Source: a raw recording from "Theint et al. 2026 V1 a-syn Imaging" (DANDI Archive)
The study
Lewy body dementias involve alpha-synuclein aggregates in cortical neurons and impaired visual perception. The authors inject primary visual cortex (V1) of Thy1-jRGECO1a mice with alpha-synuclein pre-formed fibrils, which seed aggregates, or a control solution, and image the awake mice through a cranial window over the following months.

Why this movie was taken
It is one of many recordings collected to measure spontaneous and visually evoked activity. This one shows spontaneous activity in the upper layers of V1, in front of a black screen, 2 months after injection; the file does not say which injection. Two-photon imaging of the red calcium indicator jRGECO1a, brighter when neurons and their processes fire; aggregates are not reported. Left: fluorescence, fixed contrast. Right: same field, dF/F against each pixel's 30th percentile in this clip, black 0% to white +67%; faint flickering grain is photon noise. Raw rate 10 Hz, 4 frames averaged, so 0.4 s per frame; 150 frames, 0 to 59.6 s, excerpted from mid-recording (raw frames 1372-1971 of 3000). Pixels 1.1 µm. Rigidly aligned and smoothed; motion in depth and bleaching uncorrected; brief events are blurred in time.

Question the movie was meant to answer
How much spontaneous activity do V1 neurons show at this time after injection, and how is it distributed in cells and time?

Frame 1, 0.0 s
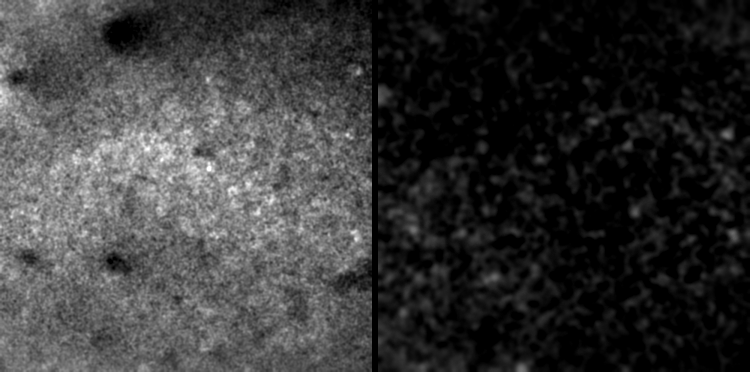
The tissue is upper-layer visual cortex of an awake mouse, where Thy1 drives jRGECO1a mainly in excitatory pyramidal neurons. Their cell bodies sit in neuropil, a dense felt of dendrites and axons, some probably the apical dendrites of deeper cells. When a neuron spikes, voltage-gated channels admit calcium, which binds the indicator and brightens it. In published Thy1-jRGECO1a lines the V1 signal halves within about 0.11 to 0.18 s of the last response peak [PMC6181368], so a brief burst can rise and largely fade within one or two 0.4 s frames, and single spikes are easily averaged away. Blood vessels carry no indicator and probably account for the dark round and elongated gaps.

With only a black screen in view, activity should come largely from recurrent cortical and thalamic input, shaped by arousal and movement. The recording asks how much of it there is and whether cells fire singly or together, two months after injection. Seeded aggregates could alter excitability or synapses, but neither aggregates nor the type of injection can be read here.

At this moment the network is near its quiet baseline. The neuropil glows with a grainy resting fluorescence and a few small bright spots, while dF/F is low nearly everywhere. The weak, diffuse elevation toward one side could be mild neuropil activity, slow drift or bleaching, and no cell body clearly stands out as firing.

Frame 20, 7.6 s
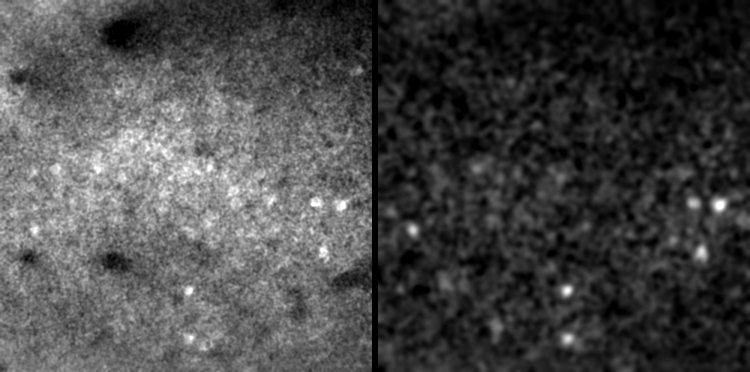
The network leaves its quiet baseline and a sparse, shifting set of neurons fires. By 2.4 s two cell bodies light up clearly, one of them near the far edge. At 3.6 s neuropil signal rises, most in the middle and lower near-side tissue, and about nine scattered cells fire strongly: the first group event. An overlapping group follows at 4.0 s, including two intense cells close together; one is lost by 4.8 s, the other by 5.6 s. At 7.6 s six or seven mostly different cells shine. One cell is bright at both 2.4 and 4.0 s, and another near the upper vessel at 3.6 and again at 6.0 s, so some neurons repeat their firing.

Each compact flash probably reports a burst of spikes, with calcium then pumped out and unbound from the indicator. Sparse firing is typical of upper-layer cortex; in rodent barrel cortex, feed-forward inhibition holds most layer 2/3 cells below threshold during sensory input [PMC6370338]. Co-active cells may share input, but chance overlap is possible.

Neuropil signal rises across most of the tissue again by 7.6 s, perhaps from broader synaptic drive or arousal. The early diffuse elevation grew until 0.8 s, had faded by 1.2 s and the background later rose again, which argues against bleaching as its main cause.

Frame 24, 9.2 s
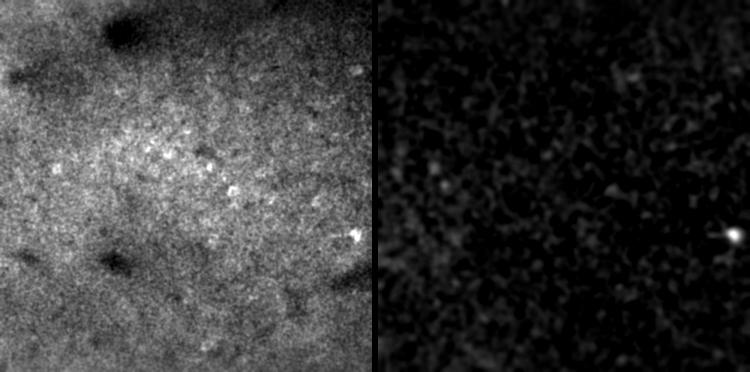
The active group disperses over about a second, and firing passes to other cells instead of stopping. Of the cells lit at 7.6 s, one brightens further at 8.0 s, dims by 8.4 s and is lost in the background by 8.8 s. This fits a short burst followed by calcium clearance and indicator unbinding. One member of the neighbouring pair dims at 8.0 s but brightens again at 8.4 s, probably from renewed spiking. At 8.8 s few cells fire although neuropil is still mildly raised, and at 9.2 s a single intense cell dominates. It is the far-edge cell that fired at 2.4 s, and the same faint process runs from it, probably a dendrite filled by spikes, so this neuron has burst again.

At 8.0 s a small fan of branches lights up for one frame. These are probably dendrites, filled with calcium by back-propagating or local spikes, though their soma is not identifiable.

Neuropil signal falls unevenly, back to about its average level at 9.2 s, perhaps as shared synaptic drive wanes. The resting pattern of cell bodies holds steady meanwhile, which gives no sign of brain movement. Several ring-shaped cells stay bright with little dF/F, showing high resting fluorescence with the nucleus excluded, not strong firing.

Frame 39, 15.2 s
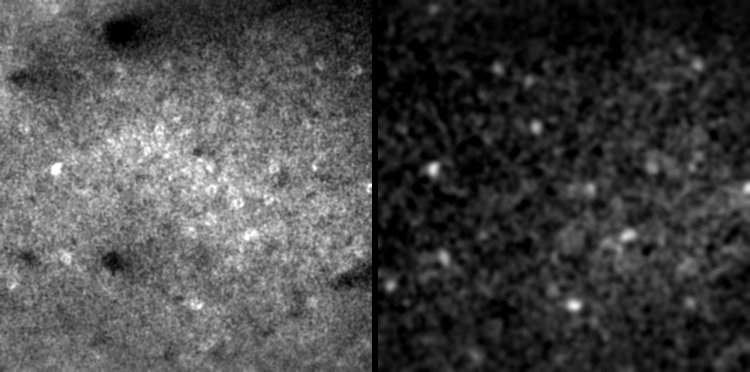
The network moves from nearly isolated firing to a broader episode in which many neurons are active together. The far-edge cell that fired at 9.2 s stays bright to 10.0 s and is quiet by 10.4 s, when the strongest cell is one that already fired at 2.4 and 4.0 s. Through 14.4 s few cells fire strongly at once. Then, within 0.8 s, about ten scattered cells light up at 15.2 s and neuropil signal rises across most of the tissue, most on the far side. One cell cut by the edge of the imaged area is already active at 13.2 s, strongest at 13.6 s and still active at 14.4 s, so it is either bursting repeatedly or sustaining its firing.

The shared rise in cells and neuropil suggests a common input, probably recurrent or arousal-related, that pushes a subset of neurons past threshold. But at 10.0 s neuropil rose across the whole tissue almost as much as at 15.2 s and only two or so cells fired strongly, and weaker rises at 11.6 to 12.0 and 13.2 s also recruited few. Diffuse input alone therefore need not trigger widespread firing. The ring-shaped somata keep the same contrast through the 15.2 s rise, so movement in depth is unlikely to account for the synchrony.

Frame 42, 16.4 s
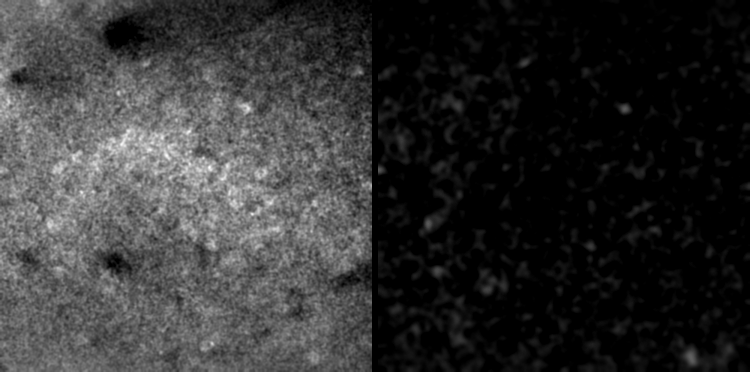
The shared episode collapses within about a second, and the network falls to a low similar to those at 1.2, 10.8 and 12.4 s. Most of the ten or so cells active at 15.2 s have dimmed by 15.6 s. Only a few outlast them, including the cell cut by the edge, which is still intense and so probably kept bursting, and a lower cell with a few fainter neighbours. The edge cell is fading by 16.0 s, when an upper neuron flashes, then dims sharply by 16.4 s. The episode thus ends raggedly, with each cell's burst stopping at its own time.

Neuropil signal falls with the cells, and by 16.4 s much of the tissue reads at or below its 30th percentile, somewhat more in the upper and far-side tissue. Shared excitation may have waned, perhaps helped by inhibition or lower arousal. The ring-shaped somata look fainter because the whole tissue is dimmer, but relative to their surroundings they are as distinct as at 15.2 s. The dip is therefore more likely a true fall in activity than a shift in depth, although missing single spikes means it is not proof of silence.

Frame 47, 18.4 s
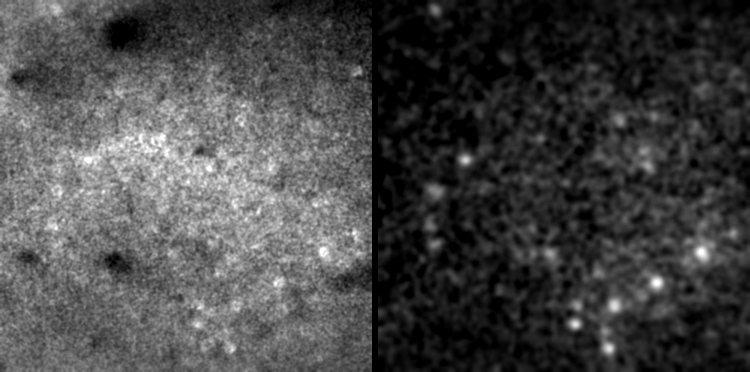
The network recovers from the dip through one strongly bursting neuron before a new group fires. That neuron is the far-edge cell that burst at 2.4 and 9.2 s, recognisable by its position and thin process. It goes from no visible response to the strongest signal here by 16.8 s and stays intense through 17.6 s, too long for a single spike, so it probably kept bursting before calcium clearance dimmed it at 18.0 s. A second neuron joins at 17.2 and 17.6 s, and a third is bright only at 17.6 s. Such strong firing while most cells stay quiet shows that one neuron's burst need not recruit its neighbours.

After near-quiet at 18.0 s, about six other neurons light up within 0.4 s, mostly in the lower far-side tissue, with a lone cell on the opposite side. Neuropil rises by up to 10% around the group but hardly at all on the opposite side. So regional a rise points to local shared synaptic input, and neither a uniform change in signal nor movement of the whole tissue explains it easily; the resting somata are no sharper during it.

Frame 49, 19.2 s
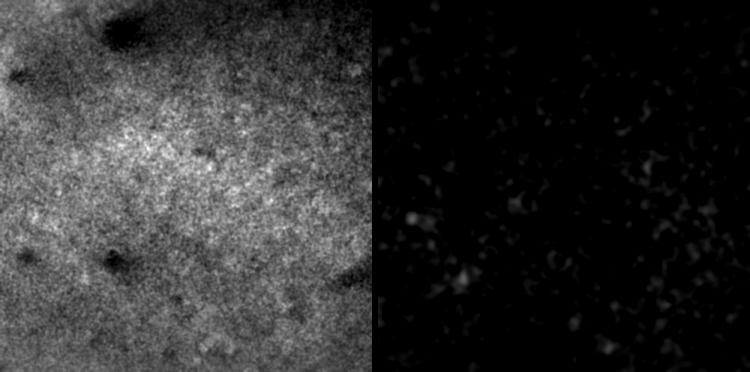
The regional burst ends within about 0.8 s, and the network returns to a low slightly deeper than that of 16.4 s. The decline is staggered: by 18.8 s the lone cell on the opposite side has nearly faded and several of the clustered neurons have dimmed, but two near the lower edge stay brighter, probably because they fired later or longer. By 19.2 s all have lost their strong signal. This pace is compatible with spiking stopping and calcium being cleared, so the group probably shared a brief drive rather than sustained excitation.

Neuropil signal falls in parallel, and most tissue now reads at or below its 30th percentile, which suggests that shared synaptic input waned as well. Only a few weak spots remain on the opposite side, too faint to count as clear bursts. The cell bodies are dimmer along with everything else, but their resting pattern is about as distinct as during the burst and the tissue has not shifted sideways, so movement need not be invoked for this low.

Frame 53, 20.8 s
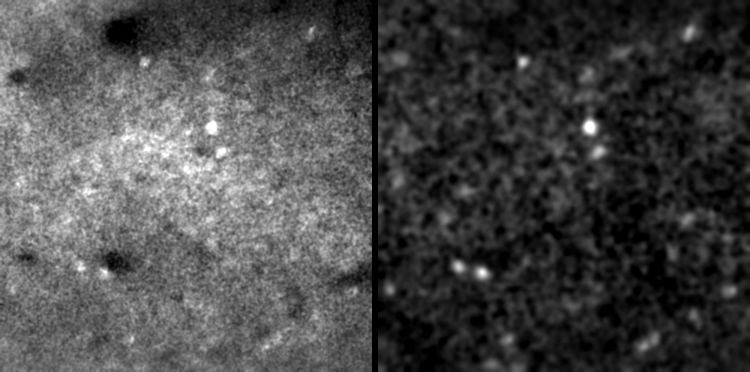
The network leaves the low through a few separate neurons rather than a tissue-wide burst. At 19.6 s one central cell and a small near-side group brighten; the group has largely faded by 20.0 s, when the central cell turns intense. It is joined by a close neighbour, a cell near the upper vessel and a weaker one beside the lower vessel. The central and upper-vessel cells also fired strongly together at 3.6 s, so this pairing repeats and may reflect shared input. All four stay detectable through 20.8 s, probably through sustained or repeated spiking, while a second cell lights up near the lower vessel.

The central cell dims at 20.4 s and is intense again at 20.8 s. Renewed bursting could explain this, but other spots appear or vanish for that single frame and the resting soma pattern is slightly weaker then, so the imaging plane may have shifted briefly while the cell kept firing.

Neuropil signal rises at 20.4 s only in the upper near-side corner and across the whole tissue by 20.8 s, after the strong cells had started. Diffuse input therefore did not visibly precede their firing.

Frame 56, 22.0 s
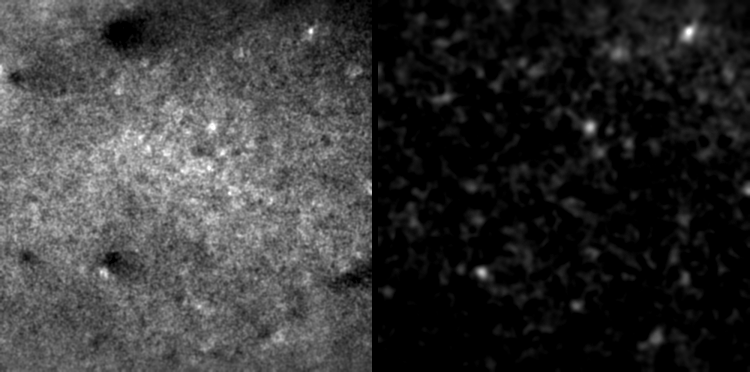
The network thins to a few persistent neurons, and a new one takes over as the strongest. The cell near the upper vessel and one of the two beside the lower vessel are lost by 21.2 s and do not return at 21.6 s, so their bursts have probably ended. The central cell, its close neighbour and the remaining lower-vessel cell all dim at 21.2 s, are bright again together at 21.6 s, then weaken by 22.0 s. Meanwhile a cell at the far upper side, faint at 20.8 and 21.2 s, brightens by 21.6 s and stays strong, probably through continued bursting.

The central cell has now been intense at 20.0, 20.8 and 21.6 s with dimmer frames between. At 21.2 s the resting somata and the vessel beside the lower cell look normal, and jRGECO1a can lose most of its signal within one 0.4 s step, so repeated bursts about 0.8 s apart are the likelier reading here. Its companions dip and recover with it, which suggests a shared, pulsing drive.

Neuropil dips and recovers in step, then reaches its lowest level of this stretch at 22.0 s except around the newly dominant cell, as that drive wanes.

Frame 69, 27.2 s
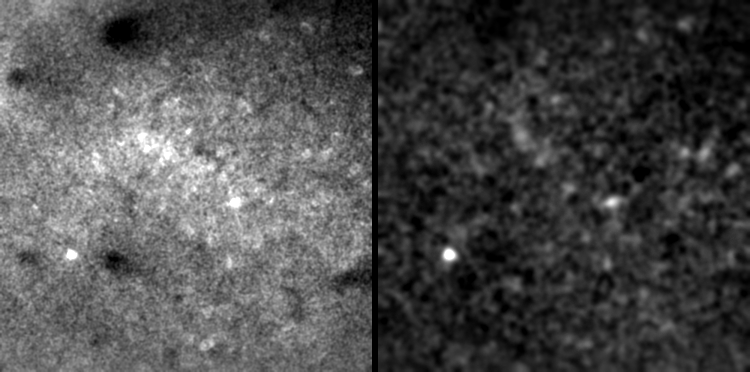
The network falls into its deepest low so far, then alternates between shared activity and near-quiet. By 22.8 s the three leading cells of 22.0 s have lost their strong signal, and between 22.4 and 23.6 s no cell fires visibly and neuropil sits 5 to 12% below its average. Spiking and shared synaptic drive have probably waned together, although so uniform a dip could include a shared change in signal level.

Neuropil is raised from 24.0 to 25.2 s. At 24.8 s it recruits only a few cells, and at 25.2 s one near-side neuron and one far-side neuron are strong; both are quiet by 25.6 s, when neuropil is low again. By contrast, a cell near the lower edge and the vessel-side cell fire at 26.0 s against quiet neuropil, and two more cells below the lower vessel join at 26.4 s.

At 27.2 s those cells have faded and neuropil signal makes its broadest rise yet, up to 10% in places. Even so, only two neurons become intense: one between the two lower vessels, not evident at 26.4 s, and a more central cell with a thin process that is probably a dendrite. This again shows diffuse input recruiting little strong firing.

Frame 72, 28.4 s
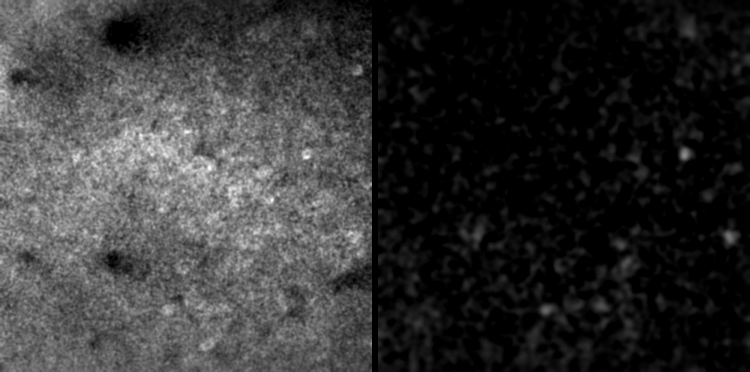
The network passes firing through a short relay of different neurons, then sinks into another tissue-wide low. The intense cell between the two lower vessels is clearly dimmer at 27.6 s and lost by 28.0 s, as expected when a burst stops and calcium is cleared. The central cell has already lost its strong signal by 27.6 s, and its process is no longer evident.

At 27.6 s, a close neighbour of the fading cell, a cell near the upper vessel and the far-edge cell that burst at 2.4, 9.2 and 16.8 s light up. The upper one lasts a single frame. The neighbour persists and the edge cell brightens to 28.0 s, when two adjacent cells lower down join, and then all weaken. By 28.4 s one other neuron on the far side, faintly active at 27.2 s, is the clearest. The edge cell has thus burst four times, at intervals of several seconds, while most cells here have fired once or twice.

Neuropil falls first by 27.6 s, while new cells fire, then more steeply at 28.4 s, most in the upper tissue. Shared drive is probably waning while the relay is carried by more selective input.

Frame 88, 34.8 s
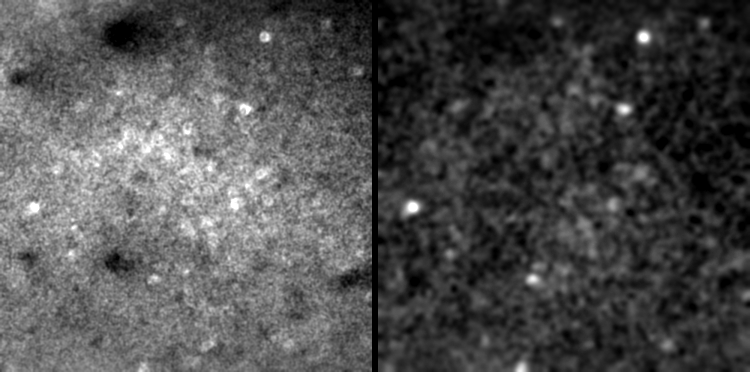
The network stays near-quiet for about five seconds, with only small groups firing, then enters another broad episode. The far-side cell active at 28.4 s is not evident at 29.6 s but shines again at 30.4 s with two neighbours near the edge, probably in a second burst. All three have lost their strong signal by 31.6 s, when one lower cell dominates; it is the lower-edge cell of 26.0 s. At 32.4 s the far-edge cell bursts once more, alone. By 33.6 s almost the whole tissue reads at or below its 30th percentile, though only about half as far down as at 23.6 s.

At 34.0 s one lower neuron bursts while neuropil is still low. Then neuropil rises partway at 34.4 s and strongly across the tissue at 34.8 s, when about five other, widely separated neurons become intense. Such scattered recruitment suggests a broad input, perhaps arousal-related, that brings only a few cells to strong bursting while inhibition probably restrains most others. Two of the five, in the upper tissue, are already weakly active at 34.0 or 34.4 s, so cells and neuropil build up together. The resting somata stay about as distinct throughout, so movement in depth does not readily explain this swing.

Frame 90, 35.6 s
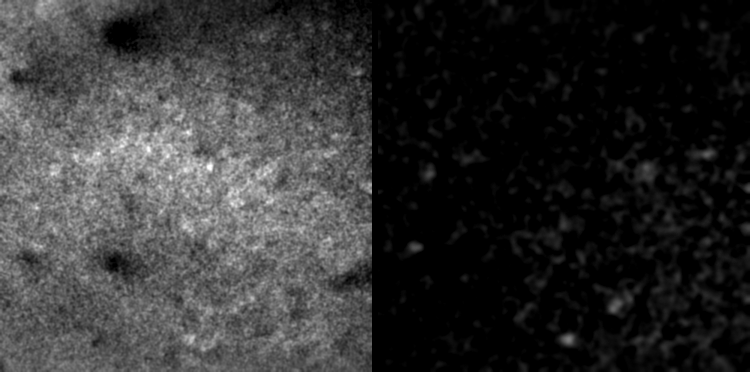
The broad episode collapses within 0.8 s, and the network drops into another low, shallower than those at 23.6 and 33.6 s. Four of the five intense neurons have lost most of their signal by 35.2 s, while the fifth, in the upper tissue, is dimmer but still clear. Two other neurons are modestly active for that one frame, one central and one near the upper edge. By 35.6 s all of these have faded, leaving a few weak spots in other places.

Neuropil signal falls alongside the cells and holds up only toward the lower far side, so shared synaptic drive has probably waned. The uppermost cell keeps only about a third of its signal after one 0.4 s step, and the clearer upper cell falls to background in the next. In published Thy1-jRGECO1a lines the signal halves within about 0.2 s [PMC6181368], so drops of this size are expected when a burst simply stops. The resting pattern of ring-shaped somata is also as distinct as before. The abrupt fall therefore reads as firing ending nearly together in scattered cells, each having received a brief drive.

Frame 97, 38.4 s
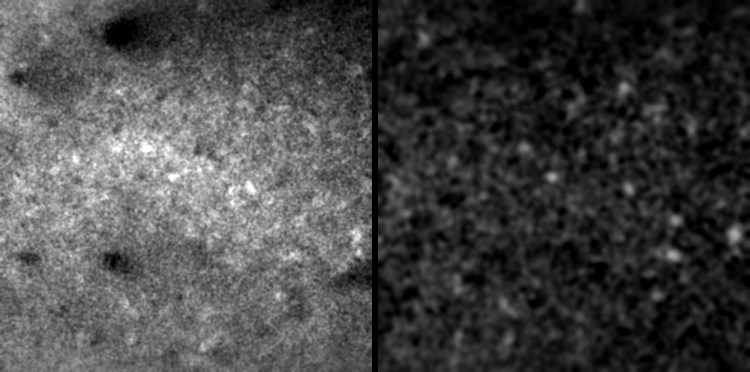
The network climbs out of the low through a succession of small, different groups of neurons, with no single broad burst of cells. After near-quiet at 36.0 s, one ring-shaped cell fires at 36.4 s; by 36.8 s it has dimmed while two neurons in the upper tissue and one just below it are bright. The upper two are the same cells that fired together at 34.8 s, so this pair has burst jointly twice within two seconds and probably shares input. By 37.6 s these have lost their strong signal and two central cells and one near the lower edge are active. Two cells on the near side then light up at 38.0 s and are fading at 38.4 s, when a far-side group near the edge vessel follows, including the recurring far-edge cell.

Neuropil signal stays near average while the 36.8 s group fires and is low at 37.2 s, then is up across most of the tissue by 37.6 s, most on the near side, and again at 38.4 s. Strong firing thus precedes the diffuse rise, so the upper pair probably received selective input. Few cells fire strongly even during the rises, in keeping with strong inhibition.

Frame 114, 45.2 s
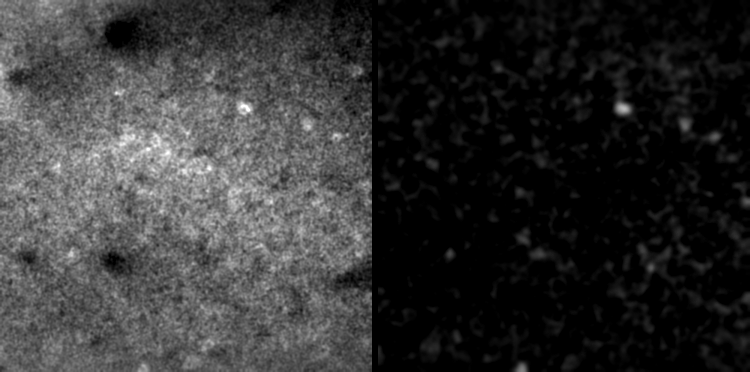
The network fires in small, changing groups, passes through a broad episode, then sinks into a modest low. At 39.6 s a central cell and one near the lower far edge stand out against low neuropil. At 40.4 s neuropil rises, most in the middle of the tissue, and about eight scattered cells fire strongly. A near-side neuron, one of those active at 15.2 s, is then intense at 40.8 and 41.2 s. At 40.8 s a curved process arches away from it, with a shorter one opposite. These are probably dendrites, loaded with calcium by spikes that back-propagated from the bursting soma. Here the soma is visible, which supports the dendritic reading of the branches at 8.0 s.

That neuron is no longer evident by 41.6 s. At 42.8 s neuropil rises across the whole tissue as strongly as in the 40.4 s episode, yet no neuron fires strongly, so shared drive of similar size recruits very different numbers of cells. By 44.0 s one neuron near the lower vessel is intense, with weaker scattered cells below and beside it and neuropil raised most nearby, suggesting partly local input. It dims at 44.4 s and is gone by 44.8 s, as calcium clearance predicts.

By 45.2 s the upper neuron of the pair seen at 34.8 and 36.8 s leads a few weaker ones as shared drive wanes.

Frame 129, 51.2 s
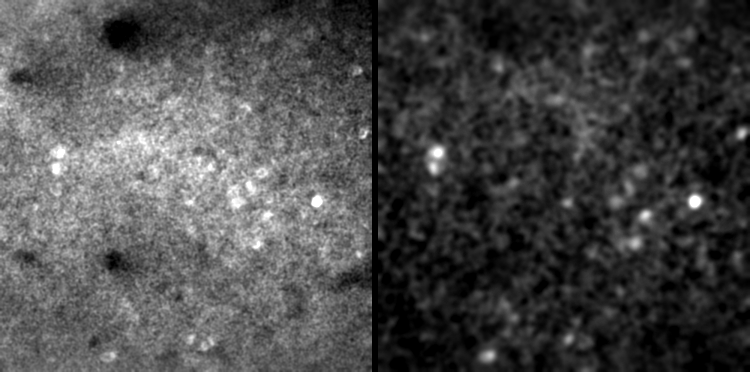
The network passes through a weak, mostly diffuse rise and then enters another broad episode. Between 46.4 and 46.8 s almost all the tissue reads at or below its 30th percentile. By 47.2 s neuropil signal is up, most clearly in the lower far-side tissue, but apart from the cell cut by the edge, last strong at 15.6 s, few neurons respond strongly. At 47.6 s a cell in the upper near-side corner is intense for one frame. At 48.0 s a near-side neuron, a central one and one near the edge vessel stand out; the first two last to 48.4 s, and all have lost that signal by 49.2 s. Two other near-side cells flash at 49.6 s against near-average neuropil.

After a second, shallower low at 50.4 s, neuropil signal rises broadly within 0.8 s, most in the upper tissue, and about seven or eight neurons fire strongly. One far-side cell is the strongest, with a cluster of weaker cells toward the centre and a bright adjacent pair on the near side. The pair's lower member is the cell active at 48.0 s and, with its dendrites, at 40.8 s, so it bursts repeatedly, while its partner was not evident at 48.0 s. Shared drive again seems to recruit a varying subset.

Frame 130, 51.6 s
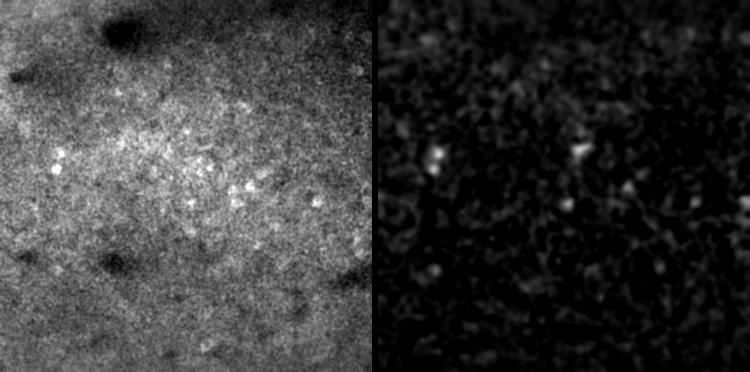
The broad episode breaks up within a single 0.4 s step, leaving a few neurons active while neuropil falls from a clear rise back to about its average level. The strongest far-side cell drops to a little over a third of its signal, and two members of the central cluster and the cells along the lower edge lose theirs. Shared synaptic drive has probably waned. The speed is what jRGECO1a allows when bursts stop, given its published half-decay of under 0.2 s in such mice [PMC6181368], and the resting soma pattern stays as distinct as at 51.2 s.

The near-side pair dims but remains clear, and two small central cells persist. Not every cell is lost at once, probably because some fired later or longer.

A compact, angular structure brightens above the central cells, inside a small gap that has been dark until now: the gap goes from about two thirds of the brightness of its surroundings to nearly match them. Because the gap kept its contrast through every earlier high and low, a new calcium signal is likelier than a shift in depth. It is probably a dendritic branch point, or a dim soma with its proximal dendrites, loaded by spikes.

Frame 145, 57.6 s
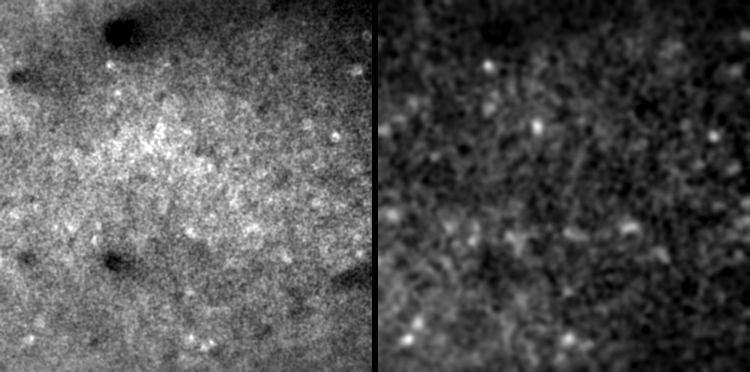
The network falls into another deep low, then rebuilds through changing groups of neurons into the strongest neuropil rise so far. The angular structure stays bright through 52.4 s and then fades, a course that fits a calcium transient. At 52.8 s almost no neuron stands out and neuropil is at its lowest since 23.6 s. A rise that peaks at 54.0 s, mostly in the upper tissue, recruits little firing and is gone by 54.4 s. At 54.8 s neuropil rises in the lower far-side tissue and one far-side neuron is intense there, staying so at 55.2 s, when a central one joins.

By 55.6 s a few scattered cells are active, including one of the small central cells from 51.6 s, probably in a second burst. Two cells at the far side are also active: the recurring far-edge cell and one near it. The latter has faded by 56.4 s but is intense again at 56.8 and 57.2 s beside a new neighbour, so it has burst twice; both have largely faded by 57.6 s.

Neuropil signal then rises broadly, from about 5% in the lower far-side tissue to 18% in the lower near-side tissue, with about nine strong cells and many weaker ones. So uneven a rise is not a uniform offset or gain change and probably reflects shared synaptic drive.

